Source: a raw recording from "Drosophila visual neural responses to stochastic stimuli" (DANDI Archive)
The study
The authors alter ion channel expression in single cell types of the fly's motion-detection circuit and ask how the timing of these cells' signals relates to the speed tuning of motion detection. CT1 is an inhibitory amacrine cell that provides input to the direction-selective T4 cells.

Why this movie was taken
It is one of many recordings of CT1, from control flies and from flies with RNAi against the calcium channel cacophony in CT1, made to measure responses to visual stimuli. This is a living female RNAi fly. Two-photon imaging (930 nm) of the optic lobe; one panel, GCaMP6f in CT1, brighter when calcium rises. The clip is a 59.69 s excerpt (195 frames, about 0.31 s apart), each the average of 4 raw frames taken at a stated 13 Hz, so faster changes are blurred. What was shown to the fly during the clip is not stored. Uniform flicker or horizontal stripes are probably stray stimulus light. Frames appear already motion-corrected; black margins and jumps can remain, and 21 raw frames were shifted back. Contrast is fixed within this movie but set separately for each movie. Scale and orientation are not recorded. The excerpt was not chosen for its content and may be uneventful.

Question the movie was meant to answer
How does calcium in CT1 behave over time during visual stimulation in a fly with cacophony RNAi in this cell?

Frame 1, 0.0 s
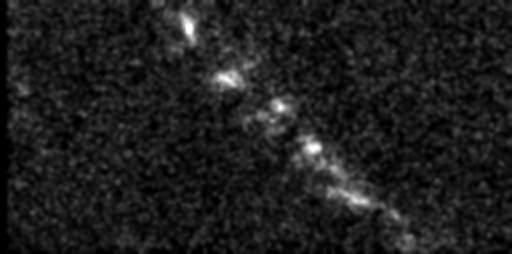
CT1 is a single inhibitory, GABA-releasing amacrine cell per optic lobe. Its thin neurites place a terminal in nearly every column, in medulla layer M10 beside T4 dendrites and in lobula layer Lo1 beside T5 dendrites [PMC5435463, PMC6338461]. The diagonal row of separate GCaMP6f-bright clusters fits a string of these columnar terminals within one layer, with almost no signal around them. The frame alone cannot tell M10 from Lo1; Lo1 terminals are larger [PMC6338461], but the scale is not recorded. Earlier work found CT1 strongly compartmentalised, so each terminal responds largely to its own column: to brightening in the medulla, to darkening in the lobula. In M10, CT1 is one of several inhibitory inputs suggested to suppress T4 during motion in its null direction [PMC13211874].

Cacophony is the pore-forming subunit of a Cav2-type voltage-gated calcium channel that supports transmitter release. RNAi should reduce it in CT1, so the experiment asks whether visually driven calcium becomes smaller or differently timed, which could shift T4's speed tuning. Residual Cacophony or other calcium channels could still carry signals.

At this moment several terminals are bright while neighbours are faint, and a few clusters contain compact hot spots with dimmer branches. Unequal calcium is one explanation; unequal indicator or terminals partly outside the focal plane are others. One frame cannot separate resting from evoked calcium.

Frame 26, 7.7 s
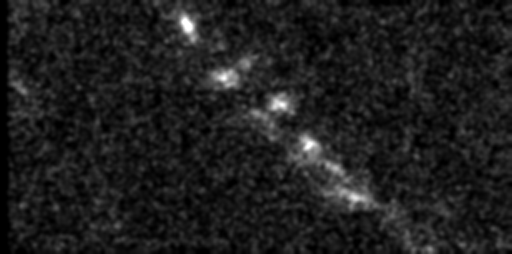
CT1's terminals hold a nearly steady calcium signal over these 7.7 s, with no rise or fall shared along the row. The same terminals stay bright and the same branches between them stay faint, so most of the unevenness noted at the start is lasting. It probably reflects differences in indicator content, resting calcium or position in the focal plane more than brief visual responses. The terminal at the upper end of the row looks dimmer and more diffuse at 1.2 and 3.7 s but compact and bright in between and afterwards; slight tissue movement through the focal plane could explain this as well as local calcium changes.

This steadiness cannot be credited to cacophony knockdown: the stimulus is unknown, there is no control here, and averaging over 0.31 s would blunt fast responses. Small column-specific signals could also be hidden in the noise.

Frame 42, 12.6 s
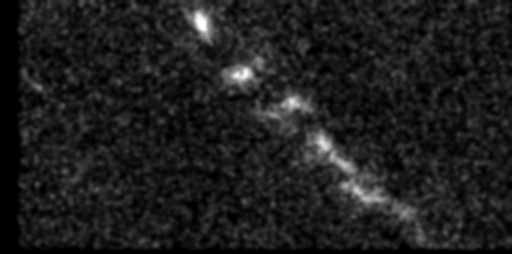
CT1's terminals again hold their calcium without a shared rise or fall: the same clusters lead at 12.6 s as at 7.7 s, and the faint branches beside them stay faint. A sustained, row-wide calcium change lasting a second or more should have stood out, so none of large size occurred here. Smaller or faster responses within single columns remain possible.

The terminals do change outline. The third from the upper end is compact from 8.6 to 9.2 s, broader at 10.2 s, compact again by 11.1 s, then spread out and joined to its side branch at 12.6 s. Because the whole row also shifts between 11.7 and 12.6 s, the last change probably reflects the brain moving, bringing slightly different neurites into the focal plane, more than calcium spreading between terminals. Nothing here separates an effect of cacophony loss from a weak or absent stimulus.

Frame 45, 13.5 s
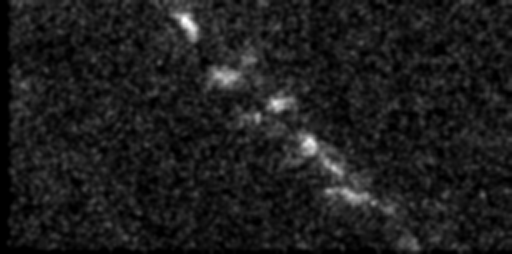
CT1's terminals still show no shared calcium rise or fall; over this second the changes are confined to single terminals and differ between neighbours. The second terminal from the upper end stays bright from 12.6 to 13.2 s, then is clearly dimmer and more diffuse at 13.5 s, while the uppermost one keeps its brightness. The third fades at 13.2 s and is bright again at 13.5 s.

Electrically isolated terminals could produce such unmatched changes, and a drop within about 0.3 s is not too fast for calcium clearance reported by GCaMP6f. But the dimming rests on one frame and comes as the whole row shifts and the side branches change outline, so slight tissue movement through the focal plane is at least as likely. If the second terminal stays dim while its shape holds steady, or recovers repeatedly, a local calcium signal would become more convincing. Neither reading yet says anything about cacophony loss.

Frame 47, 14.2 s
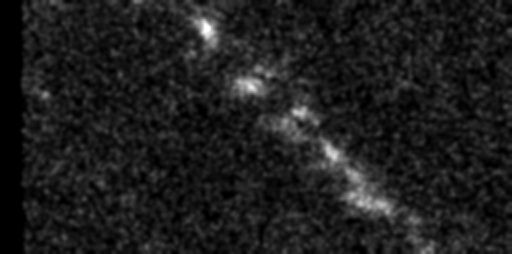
CT1's terminals still show no calcium change shared along the row, and the dimming of the second terminal at 13.5 s now looks less like a local calcium drop. Within 0.7 s that terminal partly brightens again, but it changes shape as it does so: a small hot spot appears on one side at 13.8 s, then a more compact core at 14.2 s. Its neighbours are reshaped in the same frames. The uppermost terminal blurs and sharpens again, the third spreads into its side branch, and the fourth turns from a round spot into a streak that nearly joins the fifth.

The whole row shifts again as this happens. Simultaneous reshaping during displacement fits the brain moving slightly, so that different parts of each terminal enter the focal plane. Small calcium signals in single columns could still lie underneath, but this stretch is poor evidence for them or for any effect of losing cacophony.

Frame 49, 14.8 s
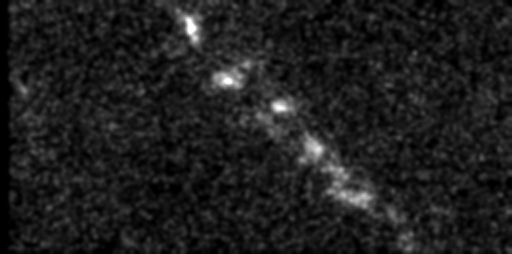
CT1's upper three terminals finish this 0.6 s compact and bright, but this looks more like a return to a sharper view than a calcium rise. The uppermost terminal smears at 14.5 s and is tight again at 14.8 s. The second broadens and then regains a small hot core, with its side branch distinct once more. The fourth and fifth do not brighten with them; the fourth changes from a streak back to a rounder spot.

The third terminal is the best candidate for a local signal, because its core brightens over two successive frames. Its side branch fades meanwhile, however, and it returns to the compact form it had at 11.1 s. That reversal, while the row is still shifting, fits the brain moving back toward an earlier focal position, and averaging during movement would add the blur at 14.5 s. A small calcium rise in that column remains possible, but no effect of cacophony loss can be read from it.

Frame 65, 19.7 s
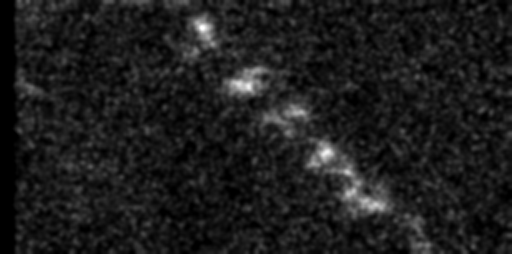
CT1's terminals still show no calcium change shared along the row, although single terminals fluctuate out of step. The uppermost is weaker at 15.7 s and bright again by 16.3 s, the third is weaker at 15.7 and 16.3 s and compact and bright at 17.2 s, and the second fades at 18.8 s while both of these are bright. Movement explains part of this: the whole row jumps by about a fifth of the spacing between terminals at 15.4 s, smearing the uppermost one just before it looks weak, and jumps again, less far, at 16.9 s. The third's low at 16.3 s and the second's at 18.8 s come while the row is in place, so small column-specific calcium signals remain possible there, as do movement in depth and noise.

The clearest change comes by 19.7 s, when the third terminal loses its bright core and its side branch stands out. The row has shifted again, by about a quarter of the terminal spacing, as it had when this terminal spread at 12.6 s. That repeated pairing strengthens the focal-plane explanation over local calcium clearance. Without stimulus times, none of this can be assigned to vision or to cacophony loss.

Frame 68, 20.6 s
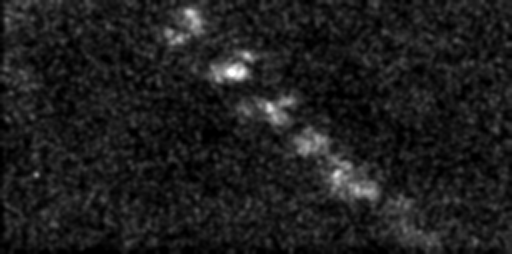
CT1's terminals show no sustained calcium change shared along the row; over this 0.9 s the brain mainly moves, bringing different parts of the terminals into view. At 20.0 s the whole row dims and smears in one direction, as expected from averaging during movement rather than a shared calcium drop, and by 20.6 s most terminals are distinct again in a shifted position.

They do not return to their previous forms. The uppermost terminal now has a clear second branch, the third shows several short neurites meeting at a small core, and the fourth loses its hot spot and becomes diffuse. These are probably different parts of each columnar arbor entering the focal plane.

The second terminal is the best candidate for a local calcium rise, since its core brightens from 20.0 to 20.6 s while the fourth fades. But it also becomes more compact and its side branch sharpens, so refocusing could explain this too. No effect of cacophony loss can be inferred.

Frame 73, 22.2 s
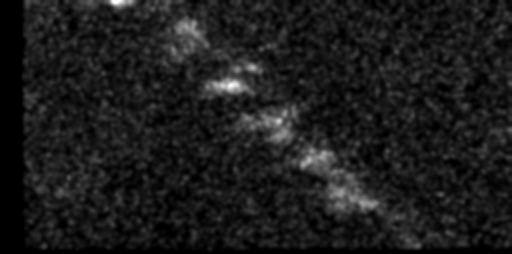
CT1's terminals all lose signal together here, the first change shared along the row, but the brain is also further from its starting position than before. From 20.9 to 21.8 s the row is about a fifth dimmer than it was up to 19 s, every terminal takes part, and the row is displaced by as much as a quarter of the terminal spacing. Blur alone would spread each terminal's signal without removing it, so a change of focal depth probably adds to it; a brief calcium fall common to these columns cannot be excluded.

The arbors are reshaped meanwhile. At 21.2 and 21.5 s the uppermost terminal narrows to a streak, the third is reduced mainly to its side branch, and the fourth gains a compact core. By 22.2 s the row has swung to the other side, the third again shows several neurites and the fourth is diffuse. The second fades and rounds up by 21.8 s, then regains its elongated core and side branch, so refocusing explains its brightening at 20.6 s better than a local calcium rise. The uppermost ends diffuse, but its total signal is not lower than before, so it has spread out and not lost calcium signal.

The very bright structure beyond it is probably another CT1 terminal. A similar shift at 14.2 s did not reveal it, so a different depth probably helped bring it into view. No effect of cacophony loss can be read from this.

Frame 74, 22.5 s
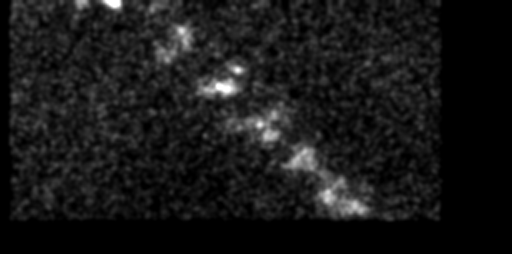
CT1's terminals brighten together within 0.3 s, ending the shared dimming of 20.9-21.8 s. The total signal of each terminal rises, by roughly 15 to 35%, and the row ends about a tenth above its level in the first 19 s. Sharpening alone would concentrate signal without adding any, so either more of each arbor has entered the focal plane or calcium has risen in all these columns. The row is still displaced and the blank margins are much wider, showing a large motion correction, so focal depth is the likelier cause.

The arbors sharpen as well. The second terminal's core and side branch become brighter and tighter, the third resolves into a small hot core with a separate lobe below it, the fourth goes from a diffuse patch to a clear wedge, and the fifth gains distinct hot spots. The third's outer neurite fades as its core tightens, which fits refocusing. The uppermost terminal again shows two branches, as at 20.6 s.

A small shared calcium rise remains possible; it would be more convincing if brightness stayed up while shapes held still. Nothing here can be assigned to vision or to cacophony loss.

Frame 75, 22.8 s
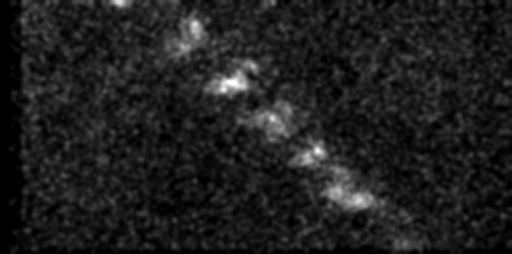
CT1's terminals keep only part of the shared brightening of 22.5 s, and they keep it unequally. The uppermost and second terminals hold their total signal, while the third and fourth lose about a fifth or less of theirs within 0.3 s and the fifth changes little. A calcium rise driven in all columns need not fade in step, but the shapes change too: the third loses its distinct lower lobe and becomes a diffuse patch around a weaker core, the second's side branch dims and blurs toward its main body, and the fifth's hot spots soften. The blank margins shrink at one side and below and widen slightly at the opposite side, so the brain has probably moved back. The faint patch now seen beyond the fifth is probably another terminal uncovered as the margin recedes, not one that has become active.

The fourth terminal's even wedge becomes a small hot core beside a dimmer lobe. Because its total signal falls as the core brightens, the signal has been concentrated and not increased, which fits a different neurite entering the focal plane better than a calcium rise in that column. No effect of cacophony loss can be inferred.

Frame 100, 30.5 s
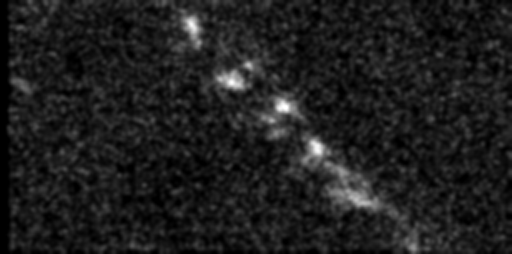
CT1's terminals lose the extra signal they carried at 22.5 s and settle into compact forms. The second terminal's total signal falls by about a quarter, mostly by 24.0 s, and then stays level. The third passes from a diffuse patch to a thin streak at 24.0 s and two separate lobes at 25.2 and 26.5 s; it then gains a bright core that persists from 28.0 to 30.5 s, and the fourth tightens by 29.2 s.

The third's core brightens while its other neurites fade and its total signal does not rise, so the same or less signal has been gathered into a smaller spot. That argues against a sustained calcium rise filling this terminal. The uppermost terminal loses its second branch meanwhile, and the third returns to a compact form seen before 19.7 s. The brain slowly settling back toward an earlier focal depth explains these changes together, and the row barely moves sideways after 28.0 s. The persistent core suggests a steadier view, not a brief visual response, and nothing can be assigned to cacophony loss.

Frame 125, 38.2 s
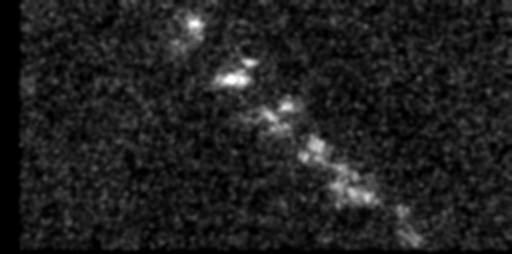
CT1's terminals change arrangement abruptly near 33 s, most likely because the brain jumps to another focal depth. At 32.6 s the third terminal still has its bright core; 0.3 s later the core has lost about half its brightness, and at 33.2 s nearly the whole row is dim and smeared. Four of the five terminals lose roughly a fifth to a third of their total signal at 32.9-33.2 s, but the second does not, and the signal is back by 33.5 s. A shift of the row at 33.2 s comes with this, so blur plus a change of depth fits better than a calcium fall shared by these columns, though a brief fall cannot be excluded.

The row comes back in a different form. From 33.5 s the third consists of several short neurites, a form it mostly keeps through 38.2 s, while the fourth is broad and the uppermost has a second branch. The second gains an elongated core and a sharp side branch, and its total signal stays about 15 to 20% above its level in the first 19 s. Much of this combination was present at 20.6 and 22.5 s, and matched changes in several columns are easier to explain by refocusing than by independent calcium signals. A slow local calcium rise in the second remains possible, although its outline also changes. With no stimulus times or control, no effect of cacophony loss can be inferred.

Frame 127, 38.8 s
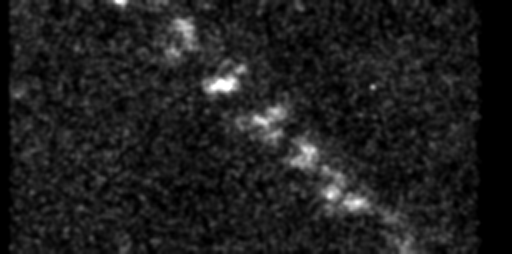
CT1's terminals dim together for one frame at 38.5 s and recover at 38.8 s, so there is no sustained calcium change along the row. The drop is about 15% of the total signal, spread over all five terminals, and precedes by 0.3 s a sideways jump of the row with wider blank margins. The brain beginning to move in depth is the likeliest cause; one frame cannot exclude a brief shared calcium fall.

Different neurites of each columnar arbor come into view meanwhile. The uppermost terminal loses its hot spot by 38.5 s and becomes a dim pair of branches. The fourth shows a small brighter core at 38.5 s, then spreads into a broader patch. By 38.8 s the fifth resolves into two distinct hot spots, as it did at 22.5 s, and both times the row was displaced and the blank margins changed. That repeat favours a returning view over a local calcium rise.

The very bright structure beyond the uppermost terminal is probably the one glimpsed at 22.2 s, brought into view by the movement and not newly active. The second terminal stays bright while its side branch dims. A sustained local elevation there remains possible, but nothing shows an effect of cacophony loss.

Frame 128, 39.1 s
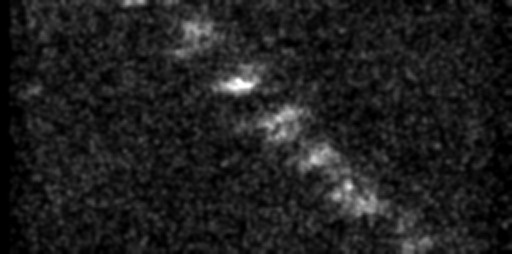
CT1's terminals smear together in this 0.3 s as the brain moves sideways, but they do not lose signal. The cores of most terminals fade, while the total signal of each is unchanged or slightly higher, which is what averaging during movement does and a shared calcium drop would not. The whole row shifts by about a fifth of the terminal spacing and the margin on one side disappears. The second terminal is drawn out along the direction of the shift and its side branch fades to a haze. The third changes from separate short neurites to a diffuse patch around a dim centre, the fourth loses contrast, and the fifth's two hot spots merge. The same smearing without loss of total signal accompanied movement at 20.0 s. Some change of focal depth probably adds to it, because the third is rearranged as well as stretched.

The second terminal's core stays bright despite the blur, so its high signal is not just one sharply focused view. High indicator content or sustained local calcium could both produce that. No visual response or effect of cacophony loss can be read from this.

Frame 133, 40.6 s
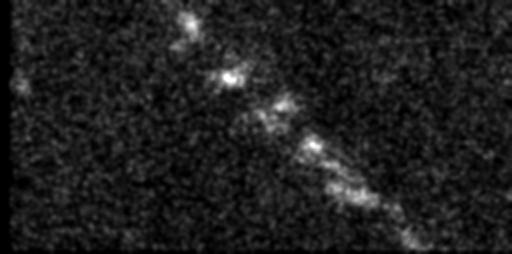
CT1's terminals sharpen again after the smearing at 39.1 s while their total signal drifts down by about a tenth, so the returning contrast is refocusing and not a shared calcium rise. By 39.7 s the third terminal separates into an upper core and a dimmer lower group of neurites, the second's side branch is distinct again, and thin signal links the fourth and fifth. The link could be a fine CT1 neurite or overlapping arbors, and does not show calcium passing between columns.

The uppermost terminal changes most: a diffuse patch at 39.1 s becomes a narrow branch at 39.4 s, then a bright, compact core that persists to 40.6 s. Its total signal hardly changes, so the same signal has been gathered into a tighter spot, and a local calcium rise is not needed to explain it. The fourth's core brightens later, by 40.6 s, as the third's weakens and the row drifts slightly. The second's core stays bright, but its total signal falls by about 15%, so its high level is already declining. No cacophony effect can be inferred.

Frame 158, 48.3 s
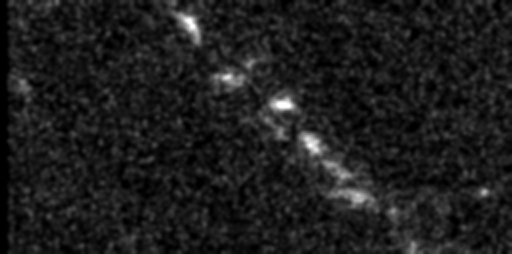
CT1's terminals show no calcium rise or fall shared along the row; instead the third slowly gains a strong core and the second gradually loses signal. The third's core brightens by 43.1 s and by 47-48 s exceeds its level early in the clip, while its lower neurites become fainter and its total signal stays about the same. The second looks bright until 45.8 s because its core is near the top of the display range, but its total signal declines from 40.6 s and is lowest at 48.3 s. The fourth stays bright and the fifth narrows toward a streak.

A thin process also enters the view far to the side of the row. Signal appears at the edge of the field from about 43-45 s, is a short streak by 46.5-47.1 s, and is a compact spot at 48.3 s. It slides toward the row by about half the terminal spacing while the row hardly moves, as expected if an obliquely running neurite is cut by a slowly changing focal plane. It is probably another CT1 branch. This makes slow drift in depth the likeliest reason for the third's stronger core and the second's decline too, although local calcium changes remain possible. No cacophony effect can be inferred.

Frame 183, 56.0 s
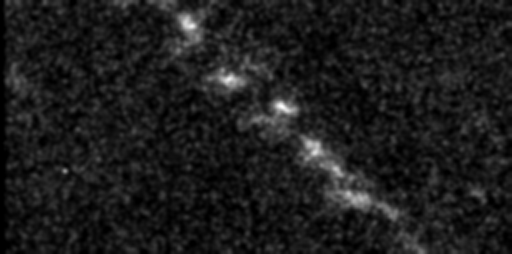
CT1's terminals switch back and forth between two familiar arrangements, most likely as the brain moves repeatedly in depth. Through 51.1 s the third and fourth terminals keep compact, bright cores and the second stays dimmer. From 51.7 to 52.3 s, with the row displaced, the third's core loses more than half its brightness and separate neurites appear, the fourth becomes a diffuse patch and the second brightens with a sharp side branch. The return is not smooth: the third's core is back at 52.6-52.9 s, the whole row is smeared at 53.2 s, the third is spread and the second bright again from 53.5 s, and the compact form settles only from 54.8 s. The second dims again by 56.0 s.

At 52.9 s all five terminals are also about a fifth below the row's usual total signal, while the row is still displaced. Such a dip accompanied earlier displacements, so depth explains it better than a calcium fall common to the columns. The neurite beside the row, a compact spot at 48.3 s, stays visible to about 51 s, is faint around 52-54 s and is compact again by 55.4 s, which also fits movement in depth.

The opposite pairing of second and third appeared around 30 and 35 s, and independent calcium signals would hardly repeat these shapes together. Small visual responses could still be hidden, and no cacophony effect can be inferred.

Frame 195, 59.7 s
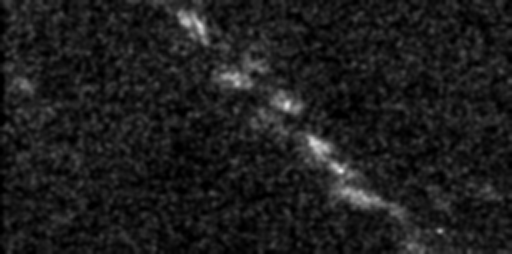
CT1's terminals end the clip without a sustained calcium change shared along the row. The second and third trade brightness again, but faster than before. At 57.2 s the second gains a brighter core while the third splits into an upper streak and lower neurites and the fourth turns diffuse. By 57.8 s the third and fourth are compact again and the second is fading. The row shifts slightly with the first switch, so movement through the focal plane remains the likeliest cause.

After 58.5 s the third flickers without the second brightening: its core weakens at 59.1 s, is bright again at 59.4 s and weakens in the last frame. These are single-frame changes, and at 59.1 s the third broadens without losing total signal. A brief local calcium fall is possible only for the last frame, where the uppermost also splits into two strands and the fourth stretches toward the fifth, which suggests another view. The second is at its lowest levels of the clip from 58.5 s.

Isolated specks at 56.0 and 59.7 s last one frame and are probably noise. The spot seen beside the row at 48.3 s is different: it is still present in the same place through 59.1-59.4 s, so it is a real neurite. Without stimulus times or a control, this clip neither shows nor excludes a cacophony effect.

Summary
CT1 is one inhibitory amacrine cell per optic lobe, with a terminal in nearly every column of medulla layer M10 and lobula layer Lo1 [PMC5435463, PMC6338461]. In earlier work its terminals are strongly compartmentalised, so each reports mainly its own column. In M10, CT1's inhibition is suggested to help T4 become direction-selective [PMC13211874]. Cacophony knockdown should reduce calcium entry through one voltage-gated channel.

Here a row of terminals kept visible GCaMP6f signal throughout, without a sustained shared calcium change. The terminals mostly switched between two arrangements. In one, the third and fourth had compact cores (0.0-19 s, 28-32 s, 41-51 s, 55-59 s); in the other, the second was brighter while the third spread into several neurites (20.6, 22.5, 33.5-39, 52.3 and 53.5 s). Brief shared dips of about 15 to 25% occurred at 20.9-21.8, 32.9-33.2 (the second terminal excepted) and 52.9 s, and the row was 10 to 15% brighter at 22.5 and 38.8-40.0 s. These came with shifts of the row and reshaping of its arbors, so the brain probably moved through the focal plane. At 39.1 s the terminals smeared without losing total signal, as blur would do. By the end the uppermost, second and fifth were about 15% dimmer than at the start but the third was not, which fits slow depth drift better than uniform bleaching.

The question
This movie does not answer how CT1 calcium follows visual stimulation after cacophony RNAi. It shows that row-wide changes were absent while the brain was steady: in the first 18 s, a shared change of about 10% lasting 1.2 s, or 20% in most single terminals, should have been detectable. Later shared dips and rises cannot be separated from movement, and brighter cores in the third terminal usually came without more total signal. Faster or smaller responses could be hidden by averaging and noise, and the brightest cores are clipped.

The steadiness is not evidence of lost channels. In another cacophony-RNAi fly of this dataset, CT1 terminals brightened together by roughly a quarter to a half for 2-3 s with the tissue in place; one control also showed large shared rises, while two others stayed fairly steady. Different, unknown stimuli could explain all of this. Stimulus times, matched controls and confirmation of knockdown are missing.

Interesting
1. Signal within a single column is uneven: the second terminal has a core and a side branch, and the third resolves into several neurites (22.5 s). These could be separate calcium compartments or just uneven indicator and focus. I am confident of the structure, not of compartments. A calcium-insensitive marker with fast volumetric imaging would test this.

2. The second and third terminals repeatedly trade brightness. Antagonism between columns could do this, but matched reshaping makes movement in depth much likelier. Recording depth with a structural marker, alongside leg or proboscis movement, would separate these and show whether behaviour displaces the brain.

3. Two structures beside the row act as natural depth markers. A faint patch is visible for most of the clip and tends to fade when the third terminal spreads. A second, thin process appears from about 43-45 s, slides toward the row by half a terminal spacing and remains to the end, as an oblique neurite would in a drifting focal plane. Both are probably CT1 branches outside this layer, though another labelled cell is possible. A z-stack tracing them to CT1 would decide.

